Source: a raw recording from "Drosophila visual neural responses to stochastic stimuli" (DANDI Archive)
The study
The authors image neurons of the motion-detection circuit in the optic lobe of living fruit flies during visual stimulation. They alter ion channel expression in single cell types to ask how input timing relates to the speed tuning of the direction-selective T4 (light edge) and T5 (dark edge) cells.

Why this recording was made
It is one of many, from a female labelled T4T5_GC6f_Mi1, apparently a genetic control carrying the Mi1 driver with no manipulation. T4 and T5 express GCaMP6f, which brightens as calcium rises (two-photon, 930 nm). Left: fluorescence, fixed contrast. Right: dF/F against each pixel's 25th percentile in this clip, from -54.2% (black) to +269.0% (white), dim pixels damped. The clip covers 0 to 59.69 s in 195 frames, from the first 780 of 11,199 raw frames, 4 averaged per frame, 1 px smoothing, enlarged 2x. Times assume 13 Hz; the series header says 3 Hz, taken as an error. Stimulus content and times and the scale are not recorded. Frames appear already motion-corrected, so black margins or jumps can occur; stripes or uniform flicker are probably stray stimulus light. The view may be rotated or mirrored, and no structures are labelled.

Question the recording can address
Does T4/T5 fluorescence change during this minute, and if so where and when?

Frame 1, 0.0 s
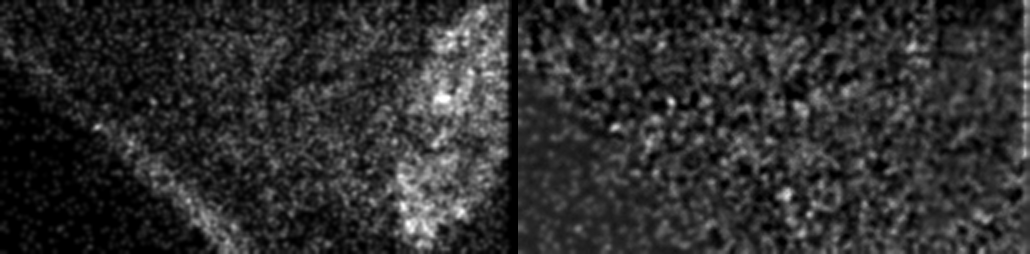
T4 and T5 are the fly's first strongly direction-selective neurons, and GCaMP6f reports calcium in both. T4 dendrites sit in medulla layer 10, where Mi1 supplies a central excitatory input for light edges along with Tm3, Mi4, Mi9 and others. T5 dendrites receive dark-edge input in lobula layer 1. Each cell compares signals from neighbouring points in space that arrive with different timing, so it responds best to one direction and a limited range of speeds. Axons of both types sort by preferred direction into four layers of the lobula plate, and the cell bodies lie in the cortex just behind it (PMC6338461, PMC6797552). The study changes ion channels in single cell types to test whether input timing sets that speed tuning; this fly appears to be an unmanipulated control.

At this moment the neurons look close to rest. The strongest GCaMP6f signal comes from a honeycomb mass at one side, probably the packed T4/T5 cell bodies. The dimmer, faintly layered tissue next to it is then probably the lobula plate with its terminals, followed by chiasm fibres and an oblique band that is probably T4 dendrites in medulla layer 10. Specks of dF/F lie mostly in the dim tissue, where few photons make noise look like activity, so single specks are not evidence of calcium signals.

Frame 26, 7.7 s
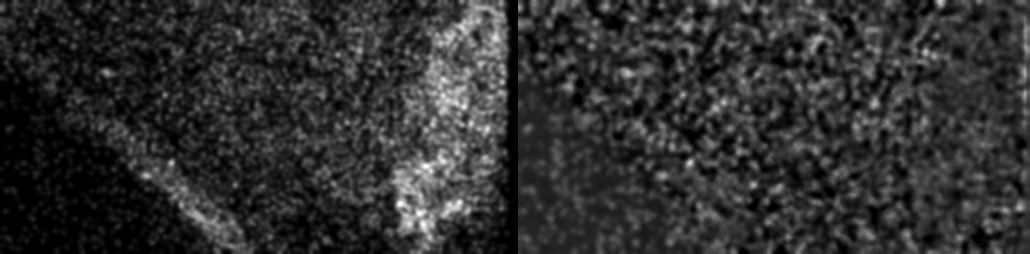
T4 and T5 stay near resting calcium for these 7.7 s. In the dim layered tissue, probably their lobula plate terminals, the signal averaged over the layers stays level, and no patch brightens and then decays as a GCaMP6f response would. The bright mass beside it, probably cell bodies, is also steady, but that says less, because somatic calcium usually follows synaptic drive weakly in such cells. The oblique band, probably T4 dendrites, keeps its place and brightness throughout, so it is labelled tissue rather than noise. Within the dim tissue the grain reshuffles from frame to frame; a short streak at about 2.5 s has gone by the next sampled moment and is too weak to call a neurite's calcium transient.

In other recordings, T4 and T5 respond weakly to static scenes and strongly to edges moving in their preferred direction. The background light is also constant here, so the quiet would fit a blank or unchanging screen, but the stimulus is unknown. Weak or unsynchronised responses in a few cells could be lost in this noise, so silence is not proven.

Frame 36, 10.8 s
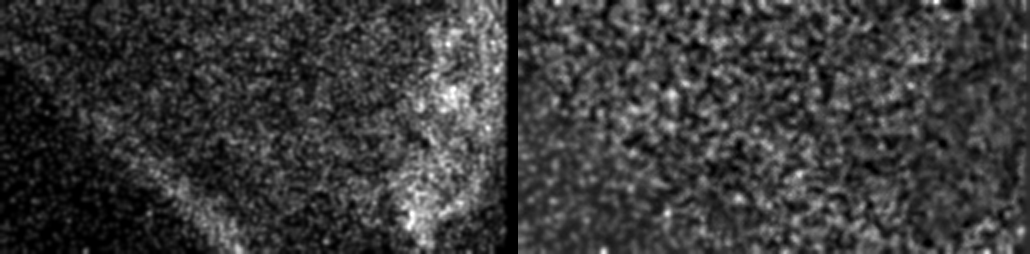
T4 and T5 still show no clear calcium response. The dim layered tissue, probably their lobula plate terminals, holds its resting signal once the background is discounted, and so do the bright mass of probable cell bodies and the oblique band of probable T4 dendrites.

What does change, from about 9 s, is a lift in background that is clearest at 10.8 s. It reaches the dark area beyond the oblique band, where little or no indicator is expressed, and adds about the same absolute amount of light to dark, dim and bright tissue alike. GCaMP6f would instead brighten most where it is most abundant and its cells are active, so this is stray light, probably from a brighter stimulus screen. In other work, T4 and T5 hardly respond to uniform flashes (PMC13211874), which could explain the quiet terminals, but whether the screen brightened uniformly or by a moving edge is not recorded.

The oblique band looks fainter and more diffuse by 10.8 s only because the added background lowers its contrast. A speck near the tissue edge at 9.8 s is gone by 10.2 s, too isolated to call a transient.

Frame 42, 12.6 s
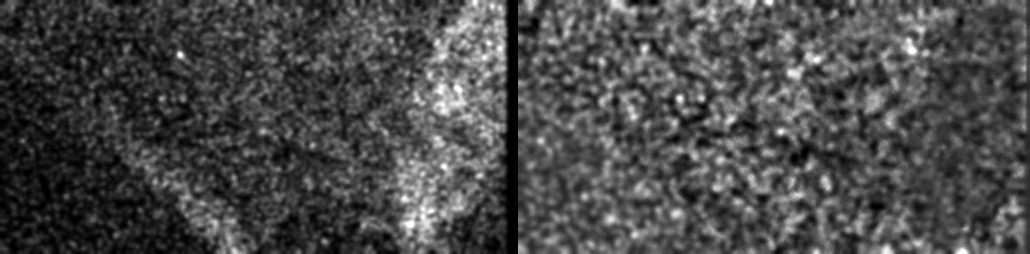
T4 and T5 give their first possible sign of activity as the stray light climbs steeply, from about a third to three quarters of the way to its coming maximum between 10.8 and 12.6 s. At 12.6 s a patch of the dim layered tissue beside the bright mass, probably lobula plate terminals next to the cell-body cortex, brightens by roughly 60% beyond what the background adds; these are the brighter grains along that border. A local response to the changing screen could look like this, but one sample cannot separate it from noise or a small tissue shift.

Elsewhere the layered tissue and the bright mass stay at rest. The general rise in dF/F across the dim tissue and in the nearly unlabelled area beyond the oblique band is stray light. The bright point in the dim tissue at 12.6 s sits where a fainter point was already present, so it is probably a small fixed labelled structure.

The oblique band, probably T4 dendrites in the medulla, gains about 20% for a single sample at 11.1 s and is back near rest by the next. GCaMP6f decays more slowly than that, so the flash is not a secure dendritic response; the softer look at 12.6 s comes from added background.

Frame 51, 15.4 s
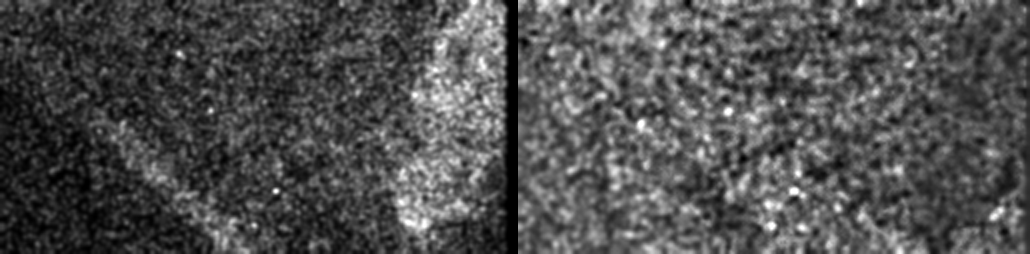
T4 and T5 terminals give at most a brief local signal before returning to rest. The patch of dim layered tissue that brightened at 12.6 s, probably lobula plate terminals beside the cell-body cortex, is still about 55% up at 12.9 s and mostly gone by 13.2 s. It appears while the stray light is still rising, when a moving edge could be crossing the screen, so a weak response is plausible; at two or three samples it is short for GCaMP6f and remains unconfirmed. The band of probable T4 dendrites and the bright mass of probable cell bodies show no lasting rise.

The stray light levels off at about 13.5 s and stays high. In another control fly of this genotype, the same light rise coincides with dF/F transients of 1 to 2 in the corresponding layers and fibres, so the stimulus can probably drive T4/T5, and the near silence here belongs to this fly or this imaging plane.

A hooked, neurite-like streak near the oblique band at 14.8 s has a faint counterpart in raw fluorescence but lasts a single sample, too short for a typical GCaMP6f transient. The bright point in the dim tissue at 12.6 and 15.4 s stays in one place, as expected of a small fixed structure. Thin dF/F lines along the border of the bright mass at 14.2 and 14.8 s fit slight brain movement.

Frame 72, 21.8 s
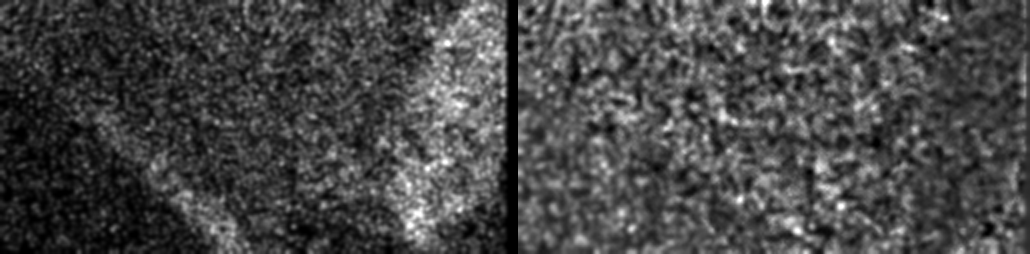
T4 and T5 show no clear calcium response through most of these 6.4 s. The dim layered tissue, probably their lobula plate terminals, stays close to its resting level, and the bright mass of probable cell bodies and the oblique band of probable T4 dendrites do the same, apart from one sample near 15.7 s in which the band is about 20% brighter. GCaMP6f signals usually fade over several hundred milliseconds or longer, so a strong response shared by many terminals should have shown here; brief or sparse activity could still be missed.

Stray light holds at its maximum until about 20.5 s and has fallen by roughly a quarter at 21.8 s. A steady bright screen that leaves the terminals quiet would fit cells tuned to motion rather than to brightness itself, if the light comes from the screen.

The inner edge of the bright mass looks softer at 18.5 and 21.8 s than at 15.4 s, and the dF/F grains at its lower outer margin give way to darker spots by 21.8 s, both more like slight brain movement or focus drift than calcium. The hooked streak from 14.8 s does not return. The bright point in the dim tissue recurs in place at 17.5 and 18.5 s, so it is probably a small fixed structure near focus.

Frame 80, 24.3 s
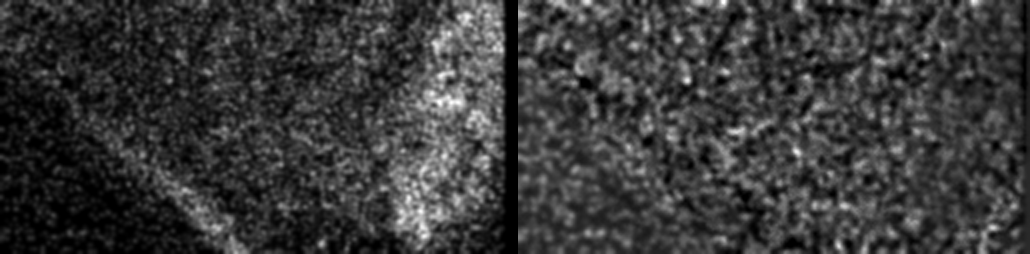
T4 and T5 now give the clip's most response-like signal so far. In the lower part of the dim layered tissue beside the bright mass, probably lobula plate terminals, fluorescence starts up at 21.8 s, peaks at 22.2 s about a third above rest, and declines over roughly 1.3 s, reaching near baseline by 23.7 s. That shape, a quick rise and slower decay over several samples, is what GCaMP6f gives and what the isolated specks have lacked. It comes as the stray light is falling, when T5 terminals could be answering a dark edge, though the stimulus is not known. The signal is weak and confined to one patch; slight brain movement is possible, so it is a candidate rather than a secure response. The short arc seen at 22.8 s lies in this area.

The bright mass, probably cell bodies, and the band of probable T4 dendrites do not follow it. By 24.3 s the dim tissue and the nearly unlabelled area beyond the band have lost about two thirds of the added light together, as expected of falling stray light, not of calcium leaving T4/T5.

The oblique band looks thinner and more continuous, and a dark margin opens at the outer edge of the bright mass at 24.0 to 24.3 s; both fit a slight brain shift. A thin streak near the band at 23.4 s does not persist.

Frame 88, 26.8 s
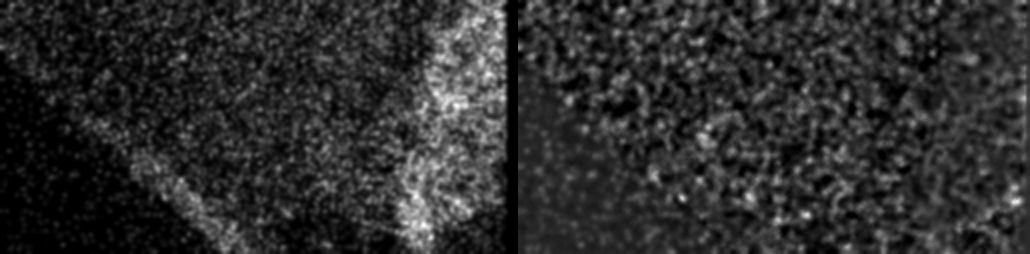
T4 and T5 return to quiet. The lower patch of dim layered tissue, probably lobula plate terminals, stays near its resting level, and no other part of the layers rises and decays. In the bright mass of probable cell bodies, a short streak along its lower edge at 25.8 s is gone by 26.5 s, and a middle patch looks brighter at 26.5 s but not at 26.8 s; neither matches a clear dF/F rise, so brain movement or focus shift is at least as likely as calcium. The new dF/F spots at 26.8 s hug the lower outer margin, where movement produces false changes.

The nearly unlabelled area beyond the oblique band darkens further and becomes more even in dF/F, and the dim tissue darkens with it, until both are back at their starting level by about 26 s. This completes the fall in stray light. In another control fly of the same genotype, large transients appear in the corresponding layers near the end of this light fall; here the layers show no such response.

A small point in the dim tissue recurs in place from 25.2 to 26.8 s, probably a fixed labelled structure, perhaps a neurite in cross-section.

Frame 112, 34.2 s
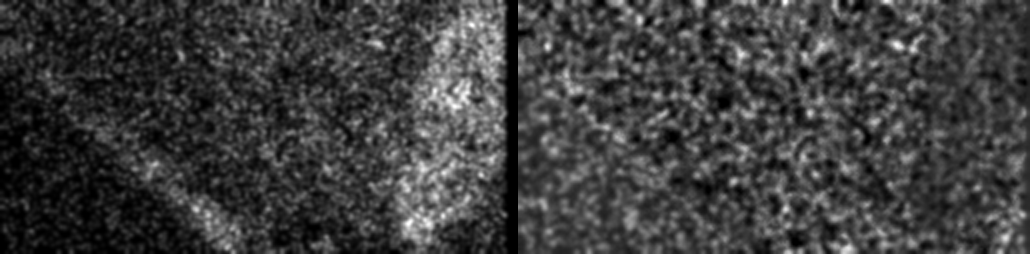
T4 and T5 terminals show no sustained calcium response, even as the background light changes again. The nearly unlabelled area beyond the oblique band stays dark through 31.7 s, lifts slightly at 32.9 s, and by 34.2 s is about halfway back to its earlier maximum, as is the dim tissue. The dim layered tissue, probably lobula plate terminals, and the bright mass, probably cell bodies, hold their resting signal once that background is discounted. Stray light adds a similar number of photons everywhere, so it raises dF/F most where resting GCaMP6f is weak, which fits this pattern better than calcium entering T4/T5. If the light comes from the screen, its return drives no large shared response here up to 34.2 s, although weak or sparse ones could be hidden.

The middle patch of the bright mass looks brighter at 32.9 s, but without a matching dF/F rise. The small point in the dim tissue returns at 31.7 and 32.9 s where it was at 26.8 s, which strengthens the reading of a fixed labelled structure.

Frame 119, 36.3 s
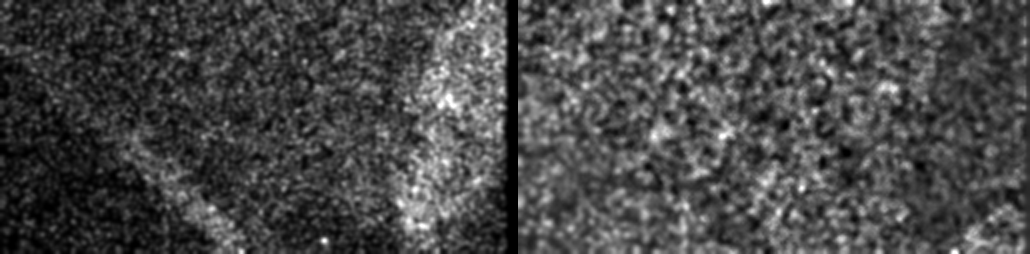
T4 and T5 still show no calcium response that stands out from the noise. The dim layered tissue, probably their lobula plate terminals, stays close to rest, as does the bright mass of probable cell bodies, whose middle patch is visible in most samples without a matching dF/F rise, as expected of dense or strongly expressing cells rather than a transient.

The background lift keeps growing, from about half to five sixths of its earlier maximum between 34.2 and 36.3 s, in the dim tissue and beyond the oblique band alike. If it is stray screen light, its steady climb brings no large shared response from the terminals.

Brighter dF/F grains come and go along the lower outer margin of the bright mass from 34.5 s and form a sharper patch from about 35.7 to 36.3 s. Raw fluorescence there stays low, so slight brain movement or added light on weakly labelled tissue is likelier than calcium in T4/T5.

Two dF/F spots in the dim tissue at 36.3 s have no clear build-up and would need to persist to count as activity. A small point elsewhere in that tissue recurs in place at 34.8 and 36.3 s, probably a fixed labelled structure.

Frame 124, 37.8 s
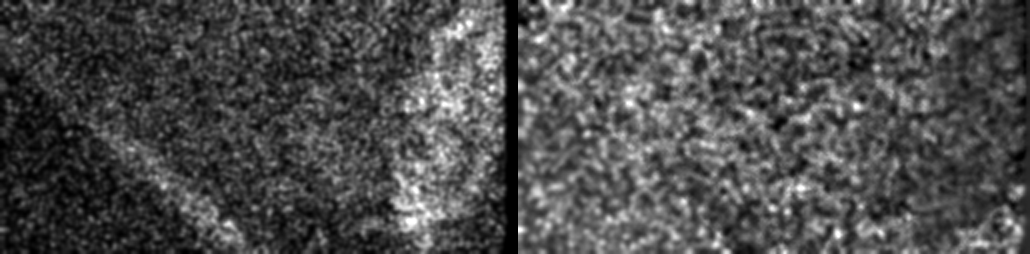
T4 and T5 give a second weak, local signal in nearly the same place as at 22 s. The lower part of the dim layered tissue beside the bright mass, probably lobula plate terminals, brightens from 36.6 s, peaks at 36.9 s about 30% above rest, and is back by 37.8 s. The stray light is just reaching its maximum, so the patch is active, if it is active, near light changes of opposite sign, as a mixture of T4 and T5 terminals could be. The neighbouring part of the bright mass, probably cell bodies, also rises by about 25% from 36.6 to 37.5 s. Such a joint rise could be shared activity but is equally what a brief focus shift would give, so this event is less secure than the first.

The rest of the layers stay quiet. The middle patch of the bright mass blends into the surrounding mottle by 37.8 s without a real local fall. The two dF/F spots in the dim tissue at 36.3 s are gone by 36.6 s, too short-lived for a typical GCaMP6f transient, so noise explains them best. The patch at the lower outer margin also shrinks, and a small ring-like feature sits there at 37.8 s, consistent with tissue moving at an edge.

The oblique band looks thinner and can be followed farther at 37.5 and 37.8 s, probably slight brain movement. The general dF/F rise across the dim tissue and beyond the band is stray light.

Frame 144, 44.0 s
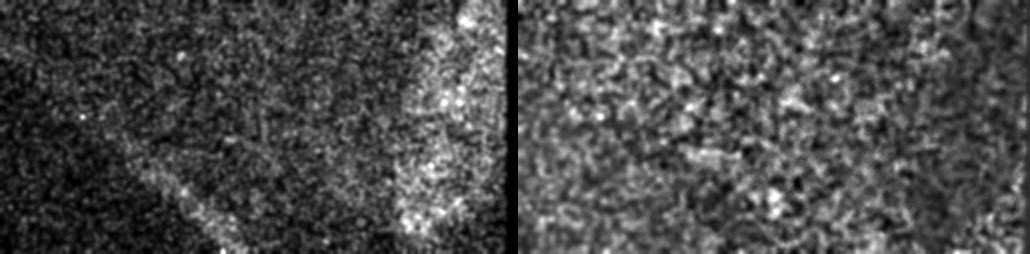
T4 and T5 show no calcium response that stands out from noise while the stray light holds steady at its maximum from 37.8 to about 44 s. The dim layered tissue, probably their lobula plate terminals, stays near rest after its brief lift at 37 s, and the bright mass of probable cell bodies does too. A few points midway along that mass and at its upper end look bright at 44.0 s without a matching dF/F rise, so they are better read as strongly labelled cells or photon noise than active ones. A steady light level with quiet terminals again fits motion-sensitive cells, if the light is the screen.

In the dim tissue, a short dF/F streak and a small compact patch stand out at 44.0 s. Neurites crossing this region could produce such signals, but neither has a visible build-up in the samples just before, so they must persist or decay gradually to count as transients. A crescent there at 38.8 s is gone by 40.0 s. A small fluorescent point sits in the same place at 41.8 and 44.0 s, probably a fixed labelled structure.

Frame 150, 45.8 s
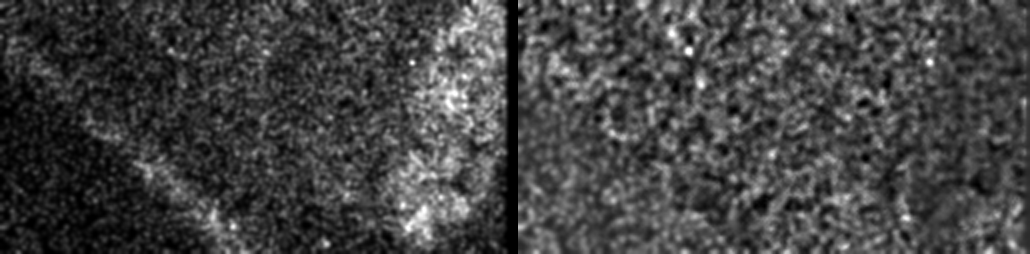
T4 and T5 still show no calcium response that stands out from noise. The dim layered tissue, probably their lobula plate terminals, stays near rest, and the bright mass of probable cell bodies keeps its pattern; its middle patch, prominent again at 45.8 s, has no matching dF/F rise.

Of the two candidates in the dim tissue at 44.0 s, the streak is gone by 44.3 s. The compact patch leaves a weaker remnant near the same place at 44.3 s but has vanished by 44.6 s. A brief transient in a small neurite could fade like this, yet without build-up or a clear counterpart in raw fluorescence, noise remains at least as likely.

A thin paired dark and bright dF/F line along the oblique band at 44.3 s is what a slight sideways shift of labelled tissue would produce. Beyond the band, the nearly unlabelled area begins to darken at about 45 s, as does the dim tissue, and by 45.8 s roughly a third of the added stray light has gone. New bright points at 45.8 s, including one beside the bright mass, have no precursor.

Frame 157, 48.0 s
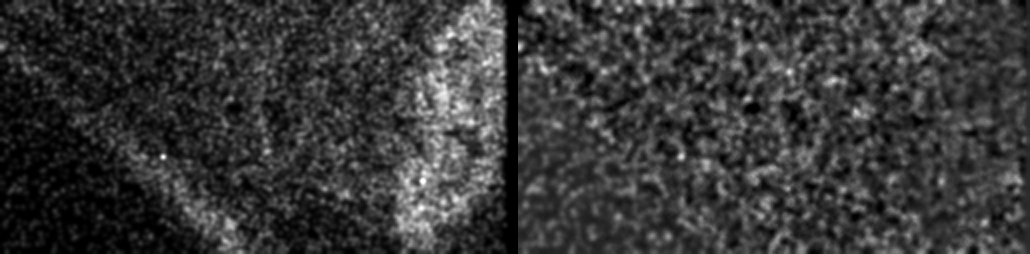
T4 and T5 still show no calcium response above the noise as the stray light falls. The dim layered tissue, probably their lobula plate terminals, stays near rest, apart from a single sample about 20% up at 47.4 s in the lower patch that brightened near 22 and 37 s, too brief to count. In the bright mass of probable cell bodies, grains shift from sample to sample but no patch rises and then decays.

The bright dF/F points noted at 45.8 s are gone by 46.2 s, faster than GCaMP6f usually decays, so noise explains them best. A similar point appears at 47.4 s in the nearly unlabelled area beyond the oblique band, where T4/T5 calcium is an unlikely source. This shows that such single-sample flashes arise without neural activity, and it weakens the earlier compact candidates too. By contrast, a point in the dim tissue returns at the same place in several samples up to 47.4 s, probably a fixed labelled structure.

The area beyond the band darkens steadily and becomes more even in dF/F; by 48.0 s about three quarters of the added stray light has gone. The small dark dF/F spots in the dim tissue then have no lasting precursor and are probably low photon counts.

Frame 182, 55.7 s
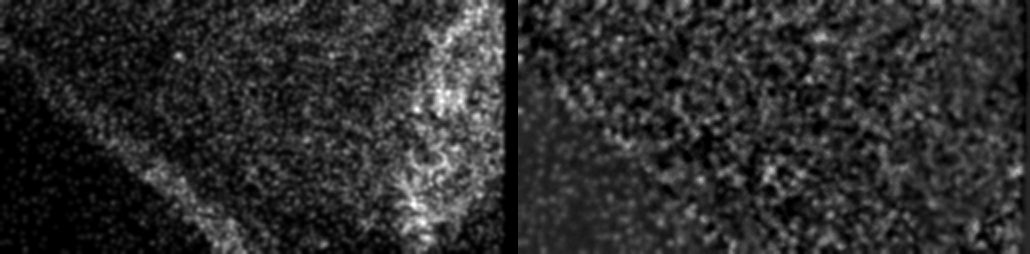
T4 and T5 still show no calcium response above the noise. The dim layered tissue, probably their lobula plate terminals, stays near rest throughout, and so does the bright mass of probable cell bodies. Its middle patch brightens in several samples and its lower part looks more net-like at 55.7 s, but without a matching sustained rise, so uneven labelling or a slight focus shift is likelier than activity.

The stray light completes its fall, losing the last quarter of its added level between 48.0 and about 49.5 s in the nearly unlabelled area beyond the oblique band and in the dim tissue; it then stays low. If the screen dimmed, the terminals gave no large shared response to it. In another control fly of this genotype the corresponding layers do respond during this light fall, so the quiet again looks particular to this fly or plane.

dF/F grains at the lower outer margin of the bright mass at 50.5 s fade by 51.7 s, suggesting movement at an edge. A small cluster in the dim tissue at 55.7 s has no clear build-up, so it must persist to count as a transient.

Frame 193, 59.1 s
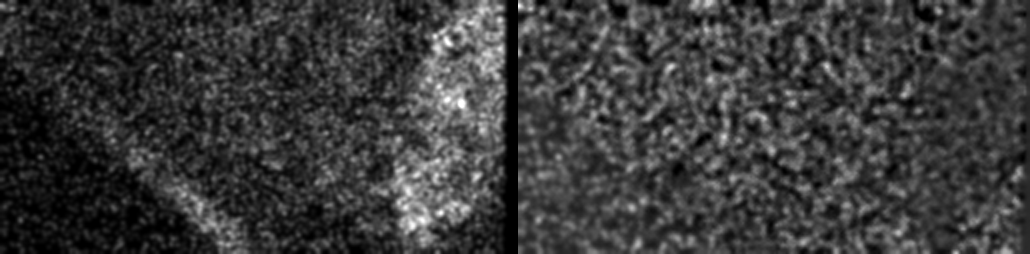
T4 and T5 near the end of the clip without a clear calcium response. The dim layered tissue, probably their lobula plate terminals, shows no sustained shared rise. The bright mass of probable cell bodies keeps its pattern, and a bright point midway along it at 59.1 s has no clear dF/F match.

The main change is a third background lift: slight from about 57 s and some 40% of the earlier maximum by 59.1 s, in the dim tissue and in the nearly unlabelled area beyond the oblique band. As before, a rise shared with unlabelled tissue fits added stray light better than T4/T5 calcium. It begins about 24 s after the previous one, which itself followed the first by about 24 s, so the light follows a repeating program, most simply a repeated stimulus.

The cluster from 55.7 s is gone by 56.3 s, and an intense point in the dim tissue at 57.8 s is gone by 58.5 s, so neither behaves like a typical GCaMP6f transient. The small fixed point stays in place throughout, fading in and out of the grain.

Over the minute, the visible fluorescence changes are mostly in shared background. Large, sustained responses are unlikely in this field; weak, local ones remain possible, most plausibly those near 22 and 37 s in the layered tissue.

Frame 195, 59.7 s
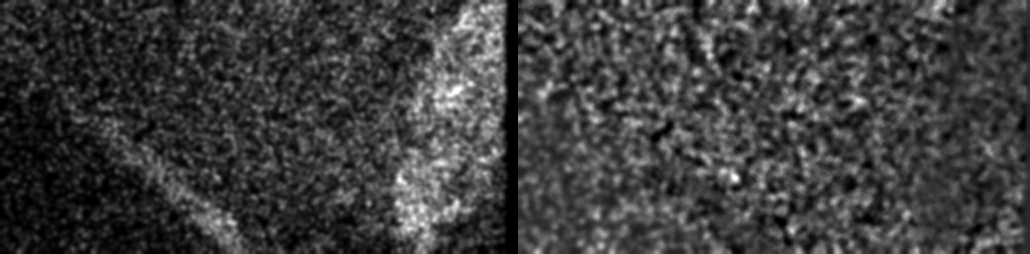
T4 and T5 reach the end of the clip near resting calcium. The bright mass of probable cell bodies keeps its pattern: its bright point from 59.1 s softens at 59.4 s and a brighter patch returns nearby at 59.7 s, again without a dF/F match, so dense labelling plus photon noise explains it better than activity. The layered tissue as a whole, probably the lobula plate terminals, shows no shared rise.

One short dF/F streak in the dim tissue, absent at 59.1 s, appears at nearly the same place at 59.4 and 59.7 s. A fine neurite's calcium transient could last this long, but the streak barely exceeds the grain, has no clear counterpart in raw fluorescence, and its decay cannot be followed. The compact bright spot at 59.7 s has no clear precursor and is equally untestable.

The background lift is still growing when the clip ends, at about half its earlier maximum, so any response to the rest of this light rise falls outside the recording. The oblique band, probably T4 dendrites, looks thinner and crisper, probably from slight brain movement.

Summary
T4 and T5 compare differently timed inputs from neighbouring points in space to detect the direction of light and dark edges, then send that signal to layered terminals in the lobula plate. GCaMP6f reports their calcium. From 0 to 59.7 s most of the labelled tissue stayed near rest. The bright honeycomb mass, probably T4/T5 cell bodies in the lobula plate cortex, kept its pattern. The dim layered tissue beside it, probably the lobula plate terminals, showed no large shared response, and the oblique band, probably T4 dendrites in medulla layer 10, no sustained one.

The clearest change was a background shared by all tissue, including the nearly unlabelled area beyond the band, and of about the same absolute size everywhere, as stray light would be. It rose from 9 to 13.5 s, held until about 20.5 s, fell by 26 s, rose again from 32.5 to 37 s, held until about 44 s, fell by 49.5 s, and was rising again at the end, a cycle of about 24 s. Weak local rises in the layered tissue, near 12.6, 22 and 37 s, came during these light changes. Most other specks and streaks lasted one sample.

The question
The movie answers this partly. Fluorescence changed throughout the field, but nearly all of that change is stray light. After discounting it, the best candidate for T4/T5 calcium is in the lower layered tissue beside the cell-body mass: a rise of about a third at 22.2 s that decayed by 23.7 s as the light fell, and one of about 30% in nearly the same place at 36.9 s as the light finished rising. A shorter patch higher in the layers rose at 12.6 to 12.9 s. They exceed the largest chance dips, but they are few, were not repeated on the matching light change of the other cycle, and a focus shift could explain the second, which included neighbouring cell bodies. Shared transients a quarter the size of those in another control fly would have stood out in the averaged layers. Sparse or weak activity could be missed, a constant elevation would be absorbed by the baseline, and uncertain timing limits judgements about decay.

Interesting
First, the near silence is unexpected. In another control of the same genotype, the same 24 s light cycle coincides with dF/F transients of 1 to 2 in the corresponding layers and fibres, so weak sensitivity to uniform light is not a sufficient explanation. Low expression, a poorly placed plane or receptive fields off the screen could account for it. Confidence in the contrast is high, in the cause low. Imaging more planes in this fly, with its stimulus log, would test it.

Second, the weak events fall during light changes, as responses to moving edges would. Confidence is low, because the patches were picked out after the fact. Averaging the patch over the many later stimulus cycles of the full recording would show whether they repeat.

Third, the tissue can be tentatively mapped: cell bodies, lobula plate, chiasm fibres, then medulla layer 10. The like-placed band in the other control fly responds when the light rises and not when it falls, as T4 dendrites should, and its bright mass barely responds, as cell bodies might. Confidence is moderate, because this fly's own band gives no response to test. A z-stack with a neuropil marker would settle it.

